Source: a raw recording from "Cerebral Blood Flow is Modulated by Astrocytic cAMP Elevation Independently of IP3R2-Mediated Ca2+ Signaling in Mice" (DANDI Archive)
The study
The authors ask whether raising cAMP in mouse cortical astrocytes, using the blue-light-activated adenylyl cyclase bPAC, affects blood vessel diameter, and whether calcium release through IP3R2 is needed. Startle, whisker stimulation, control mice and IP3R2 knockouts serve as comparisons.

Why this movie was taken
It is one of several whisker-stimulation recordings made for comparison, and was not chosen for what it shows. A control-group C57BL/6j female, 12 weeks old, under ketamine-xylazine, received 2 min of whisker stimulation; its start time is not stored. Somatosensory cortex is seen from above with a one-photon macroscope. Albumin-mScarlet labels blood plasma, so surface vessels are bright. Left: fluorescence. Right: smoothed change from the first 20 s (mid-grey none, white brighter, black dimmer; range ±10.7%). Bright lines on both walls mean widening, dark lines narrowing; one bright and one dark wall means movement. Slow, even brightening of all vessels can come from the background bleaching. The clip runs 0 to 318 s in 160 frames, 2 s apart, each averaging 10 raw frames (5 Hz), so fast events are blurred. Small sideways shifts were corrected and broad brightness changes divided out. Scale not recorded; orientation may be rotated or mirrored.

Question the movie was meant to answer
Do the diameter or brightness of cortical surface vessels change during a recording with 2 min of whisker stimulation, and if so, when and in which vessels?

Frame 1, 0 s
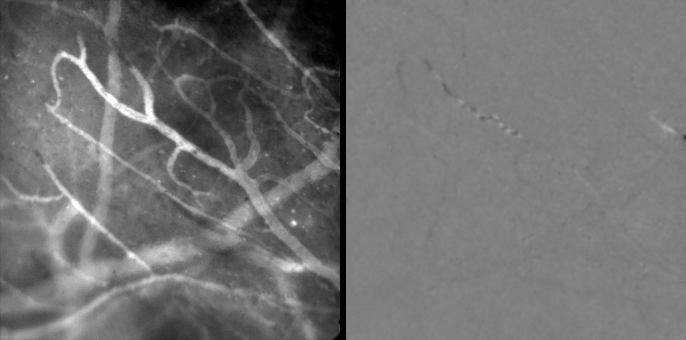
The cortical surface is supplied by pial arteries whose smooth muscle sets their diameter; they feed penetrating arterioles, and capillary blood returns through thin-walled veins. When whisker input activates somatosensory neurons, signals from neurons, astrocytes and endothelium normally relax arterial muscle, so local flow rises within seconds. This recording tests that response in a control mouse, as a comparison for driving astrocytic cAMP directly. Ketamine-xylazine may itself alter vascular tone and reactivity.

Albumin-mScarlet fills the plasma, so each lumen shines while unlabelled blood cells exclude the signal. Broad, soft-edged trunks, probably pial veins, lie beneath or out of focus relative to sharper, narrower vessels that cross over them. Some of these may be arteries, others dural vessels; shape alone does not settle it.

The network is near its baseline calibre: the change map is almost uniformly grey, with no paired wall lines, as expected because this frame belongs to its own reference period. The exception is the branched, sharply focused vessel, whose lumen carries alternating bright and dark beads. These probably reflect clumps of blood cells separated by plasma, moving slowly enough to survive the 2 s averaging. They report uneven lumen content, not dilation. Whether stimulation has begun is unknown.

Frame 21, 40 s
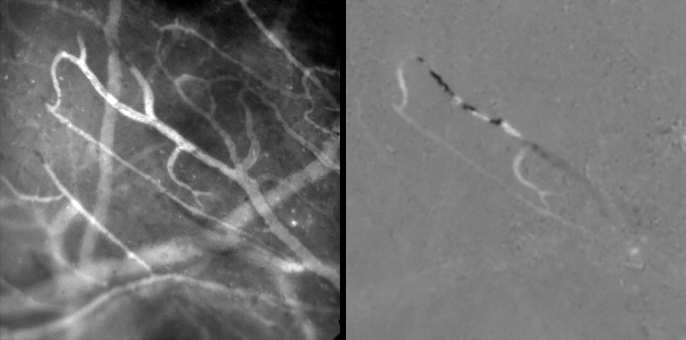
The sharply focused branched vessel is starting to move its contents, very slowly, toward its looped end, while no widespread vascular response is visible. Its beads held their places from about 14 to 26 s, so flow was almost stopped; from about 28 s they creep toward the loop at roughly one vessel width every 10 s and merge into longer dark and bright stretches. Clumps of blood cells separated by plasma, carried along a nearly stalled lumen, explain this best. The shifting pattern is also present in the unclipped change map, so clipping of the brightest lumen in the displayed picture does not create it.

The descending limb of the loop and the curved side branch brighten along their lumens, faintly by 16 s and more strongly after 28 s, with a smaller rise in the thin vessel continuing from the loop, while the trunk beyond the beads dims slightly. The branches are probably receiving more plasma and the trunk more cells; simulations of branching arterioles show that a slow-flowing branch can take nearly cell-free plasma (PMC4552763). The limb and side branch do not widen measurably, so plasma content is a likelier cause than dilation.

The broad probable veins and other vessels show no paired wall lines. This local change began without any sign of functional hyperaemia.

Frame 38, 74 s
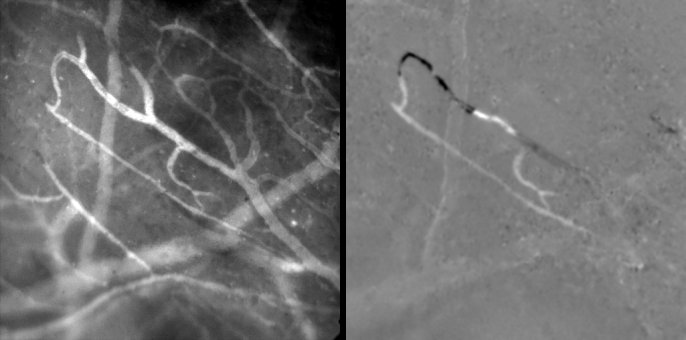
The broad, soft-edged probable vein that passes beneath the beaded stretch is widening. From about 62-64 s both its walls brighten together, more strongly on one side, and by 74 s it is about 2-4% wider, depending on the stretch measured; it had not changed before 60 s. The broad vein nearer the lower trunk brightens along one wall at the same time. The paired lines argue against sideways movement, and the small sharp vessels keep their width, so blur or a focus change is unlikely. A vein could distend this way when more blood arrives from relaxed arteries upstream, so whisker stimulation may have begun at about 60 s, although no dilating artery is identified here.

The branched vessel was creeping before this. Its dark front, advancing at about one vessel width every 8-10 s, rounds the loop's apex by 68-74 s, while its trailing boundary moves the same way. In the fluorescence itself the apex now has a dark core between two thin bright rims, without a narrower outer width. A column of packed blood cells with a sleeve of plasma along the wall fits this better than constriction. The thin vessel beyond the loop brightens steadily while most neighbours barely change, so bleaching alone does not explain it.

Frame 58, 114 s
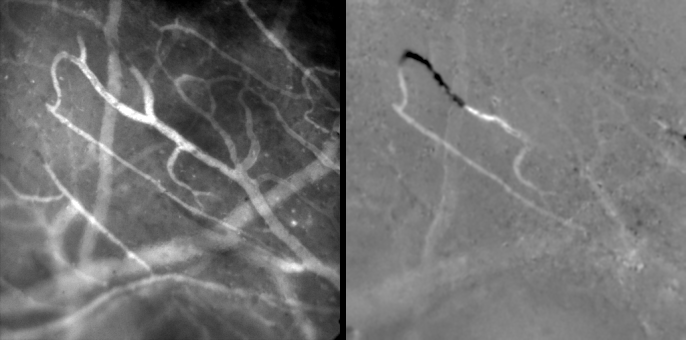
The broad probable vein beneath the beaded stretch stays wider, about 1.5-4% above its starting width, after peaking near 76 s. Its lumen also brightens slowly, which makes the walls harder to see, but both edges remain outside their baseline positions. This looks like a sustained venous distension rather than a flicker, as expected if raised inflow is being held. The sharp vessels and the lower trunk show no comparable widening.

The blood column in the branched vessel was abruptly pushed back. Its dark front reached furthest into the descending limb at 88-90 s, then withdrew to the apex by 94-96 s, retreating several limb widths in a few seconds. The trunk's dimming vanished over the same seconds while the side branch's fork and the lower limb lost brightness. A smaller push-back followed at about 104-108 s, when the fork lost nearly all its added brightness, and the slow creep toward the loop resumed by 114 s. A shift in pressure or resistance between these connected branches could explain both reversals. They came well after the vein had widened, and the column had been creeping before that, so neither is clearly tied to the whiskers.

At 114 s a few thin branches beyond the trunk brighten faintly without resolved wall pairs, which could reflect plasma content.

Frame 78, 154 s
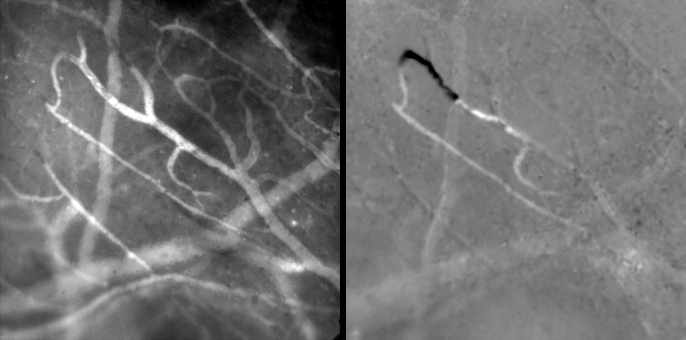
The probable vein beneath the beaded stretch remains about 1.5-5% wider than at the start, so the distension that began near 62 s is being held. Its width neither grows steadily nor relaxes over this interval, unlike the slow rise in lumen brightness, which probably includes background bleaching.

The branched vessel's contents shift back and forth within a slow creep toward the loop. By 120 s the side branch's fork regains plasma brightness; by 128 s the dark front reaches further round the loop's apex, and the trunk just beyond the side branch dims by 134 s. The creep slows almost to a stop by about 148 s, then between 152 and 156 s the front, fork and trunk reverse together, echoing the earlier push-backs. This recurrence supports plasma and cells being redistributed between connected branches as pressure or resistance changes. Meanwhile the dark beads fuse into a nearly continuous stretch whose trailing boundary moves toward the loop, consistent with cells packing together.

The thin branches that brightened at 114 s had faded by 120 s, so bleaching is an unlikely cause. The lower trunk's brightness flickers by about 1%, as it has since about 46 s, while its width does not increase; this is more likely varying plasma content than dilation.

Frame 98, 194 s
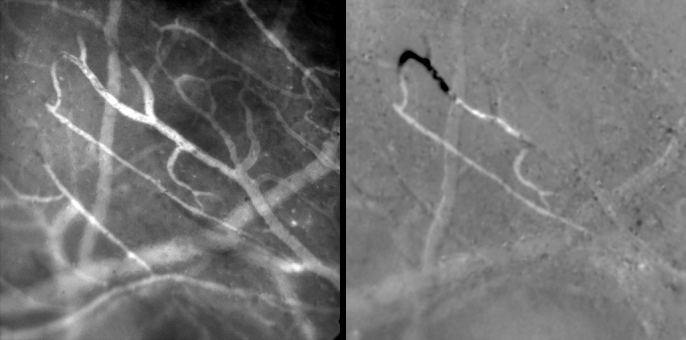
The probable vein beneath the beaded stretch narrows again. It stays about 1-6% wide of baseline until about 182 s, then both walls dim together over 184-190 s, ending its held distension: the upper stretch falls to or below its starting width and the lower stretch comes close to it. One wall of the other broad vein dims in the same seconds. The distension lasted about 120 s, from 62-64 to about 182-184 s, matching the 2 min whisker stimulation, so the stimulus probably ran from about 60 to 180 s. A vein would relax like this as extra inflow ends, but the arterial step is not identified here.

The branched vessel keeps its own, slower course. After the push-back near 154 s, its fork regains brightness, its dark front edges round the apex and its trailing boundary creeps toward the loop, lengthening the plasma-rich stretch behind. The column's rear looks notched by 180-194 s, so cells there may be loosening or rearranging. At the apex a dark core still lies between two faint rims, as expected of packed cells rather than a collapsed lumen.

The lower trunk dims for a moment at 168 s and recovers by 172 s, which is flicker. The broad vein crossing that trunk shows one bright edge and a darker opposite edge by 194 s, with unchanged width, so it is mainly shifting sideways.

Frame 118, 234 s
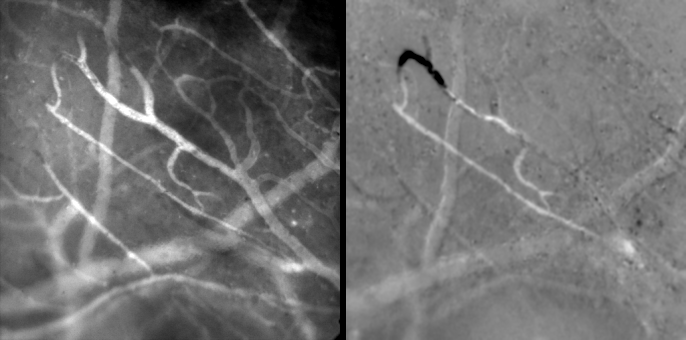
Plasma or leaked albumin-mScarlet has probably collected where the thin vessel beyond the loop runs toward the lower trunk. A compact patch there, faint through 222 s, brightens sharply over 224-228 s, reaches its greatest extent by about 230 s and is slightly dimmer at 234 s. A fainter spot had already glowed at this confluence around 44 s and until about 170 s, so signal there comes and goes. A pocket of cell-poor plasma could do this. So could a small leak or a local focus change; clearing would favour passing plasma, while continued spread would favour a leak. It starts about 40 s after the vein narrowed, so it is not part of the vein's response.

In the branched vessel, the trunk's slight dimming fades from about 208 s while the side branch and fork stay bright and the dark front holds near the apex, so the three do not always swing together. The column's rear still creeps toward the loop, more slowly than before.

The vein crossing the lower trunk brightens along one edge with a darker opposite edge and no change in width, which marks sideways movement. The vein beneath the beaded stretch also drifts sideways; one lower wall keeps moving outward while the other stays below its stimulated brightness, so renewed distension is not established.

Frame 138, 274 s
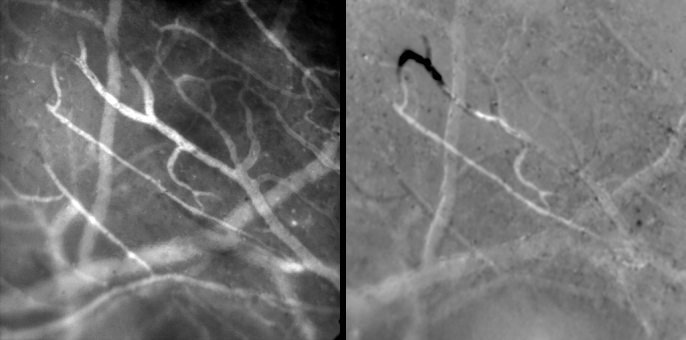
The patch where the thin vessel nears the lower trunk was probably a pocket of cell-poor plasma that has since been diluted or carried away. It shrinks and fades gradually from 240 s to faint mottling by 274 s without a growing halo. This weakens my leak suggestion, although a passing focus change remains possible.

As the patch fades, the lower trunk brightens by about 1% from 258 s, along with faint brightening in a few thin branches. Its width does not increase, so a higher plasma fraction is likelier than dilation.

In the branched vessel, packed blood cells now darken the apex until its core is slightly darker than the tissue beside it, with faint rims still apart. A collapsed lumen should fade to tissue brightness, so light-absorbing packed cells fit better. The short branch leaving next to the column has also dimmed progressively, so cells may be filling it too. The dark front holds near the apex and the side branch stays bright. Dark breaks interrupt the plasma-rich stretch behind the column, probably as blood cells re-enter or rearrange there.

The broad veins brighten slowly and drift sideways by a fraction of their width, without a second paired widening and narrowing. That fits bleaching and movement after the response ended.

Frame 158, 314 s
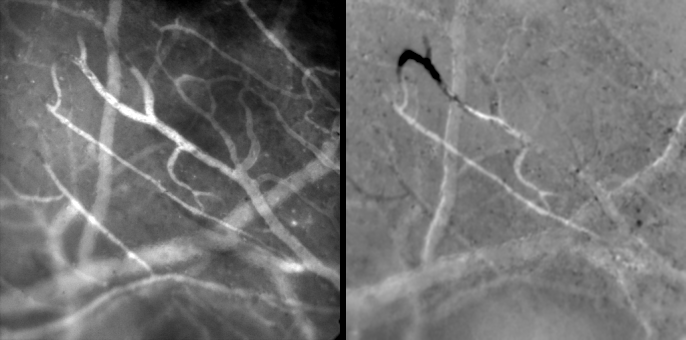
The cortical surface shows no new coordinated dilation in this last stretch. The lower trunk's brightening dips at 288-290 s, returns by 300-308 s and softens again, with no increase in width, which fits fluctuating plasma content or focus better than relaxation of its wall. The mottling at the nearby confluence brightens briefly around 290-300 s and stays put without spreading, further weakening the leak idea.

The broad vein crossing the trunk brightens along one edge while its opposite edge is darker than the surrounding tissue, and its width is almost unchanged, so it has mainly moved sideways. The other broad vein also favours one edge, most strongly in its lower stretch. That stretch measures a few percent wider than at the start, but the excess lies mainly at the wall toward which the vein has drifted, so slight filling cannot be separated from movement.

In the branched vessel, the dark column still ends near the loop's apex because its contents have almost stalled. The apex core is now darker than the adjacent tissue, as a packed column of light-absorbing blood cells would be. Behind it, the dark breaks shrink by 314 s and the plasma-rich stretch becomes more continuous, so cells may have rearranged again. None of these changes has the paired-wall form of a dilation.

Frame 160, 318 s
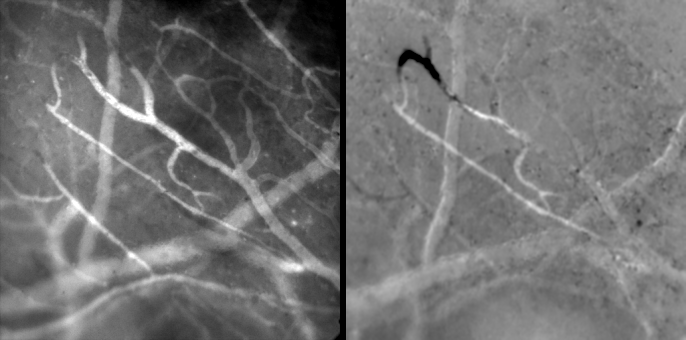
The pial network does not visibly change in these last four seconds. In the branched vessel, the dark column still ends near the loop's apex, with the plasma-rich stretch behind it, so the nearly stalled arrangement of cells and plasma persists. The lower trunk and broad veins differ from 314 s by no more than frame-to-frame flicker, and the veins' brightening remains uneven between their two edges.

Two kinds of change can now be told apart. The probable vein beneath the beaded stretch widened at 62-76 s and narrowed at 184-190 s, a reversible response of about 2 min that fits whisker-driven hyperaemia reaching the veins. The dark column and the brighter thin vessel developed from about 28 s, before that, and never returned to baseline, which fits slow local redistribution of cells and plasma instead. The stimulus time is inferred rather than recorded. No artery in this field was shown to dilate, but small or brief arterial dilations could still have escaped detection, especially with 2 s averaging.

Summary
Pial arteries supply the cortex by adjusting smooth-muscle tone, and veins drain it; active neurons normally trigger arterial relaxation. Two separate processes appear here. The broad probable vein beneath the beaded vessel widened from 62-64 s, reached about 2-4.5% by 76 s, and narrowed again at 184-190 s, with both walls changing together. The broad vein nearer the lower trunk showed a weaker change at one wall at the same times. Independently, the sharply focused branched vessel was nearly stalled. Its beads held still at 14-26 s, then crept toward the loop from about 28 s, at about one vessel width every 10 s. A dark column rounded the apex by 74 s, was pushed back at 90-96 s, 104-108 s and 152-156 s, then crept ever more slowly to 318 s. Its side branch and the thin vessel beyond the loop brightened. A bright patch near the lower trunk rose at 224-228 s and largely faded by 274 s.

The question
Yes, diameter changed, slightly and reversibly, in at least one broad probable vein. Its widening lasted about 120 s, the length of the stimulation, and other control recordings of this protocol show wall changes at about 62 s, 184 s or both. Stimulation therefore probably ran from about 60 to 180 s, although this is inferred. No artery could be identified as dilating: the sharp vessels and trunk did not widen by more than about 2%. Mice breathing freely under ketamine-xylazine become hypercapnic and give smaller, slower responses (PMC7317444), which could blunt arterial change if this mouse breathed freely. Brightness also changed. The veins' slow rise, which continues after the narrowing, resembles that in the other controls and fits bleaching, with a later sideways drift. The branched vessel's changes began before the probable stimulus and did not recover, so they are unlikely to be whisker-driven.

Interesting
1. The vein's widening rose over about 14 s, was held, and fell within about 8 s. Passive distension by raised inflow is likely, but vessel identity and the arterial cause are unproven. I am fairly confident of the timing, less of the exact size. A recorded stimulus trigger, and arterial and venous walls imaged together, would test it.

2. The loop's apex lost its plasma signal and did not regain it. At 74 s a dark core lay between two bright rims without a narrower outer width, and at the end the core was darker than neighbouring tissue. This favours packed, light-absorbing blood cells over constriction or collapse. Whether the vessel is pial or dural is unknown. Line scans with labelled red cells and a wall marker would settle it.

3. Abrupt push-backs of the column coincided with opposite changes in the trunk and the side branch's fork. Plasma and cells are probably being repartitioned as pressure shifts; simulations show that slow branches can receive nearly cell-free plasma (PMC4552763). What triggers the push-backs is unknown. The patch near the lower trunk may be another passing plasma pocket, since it faded without spreading, though focus could contribute. Full-rate frames and tracked red cells would help.

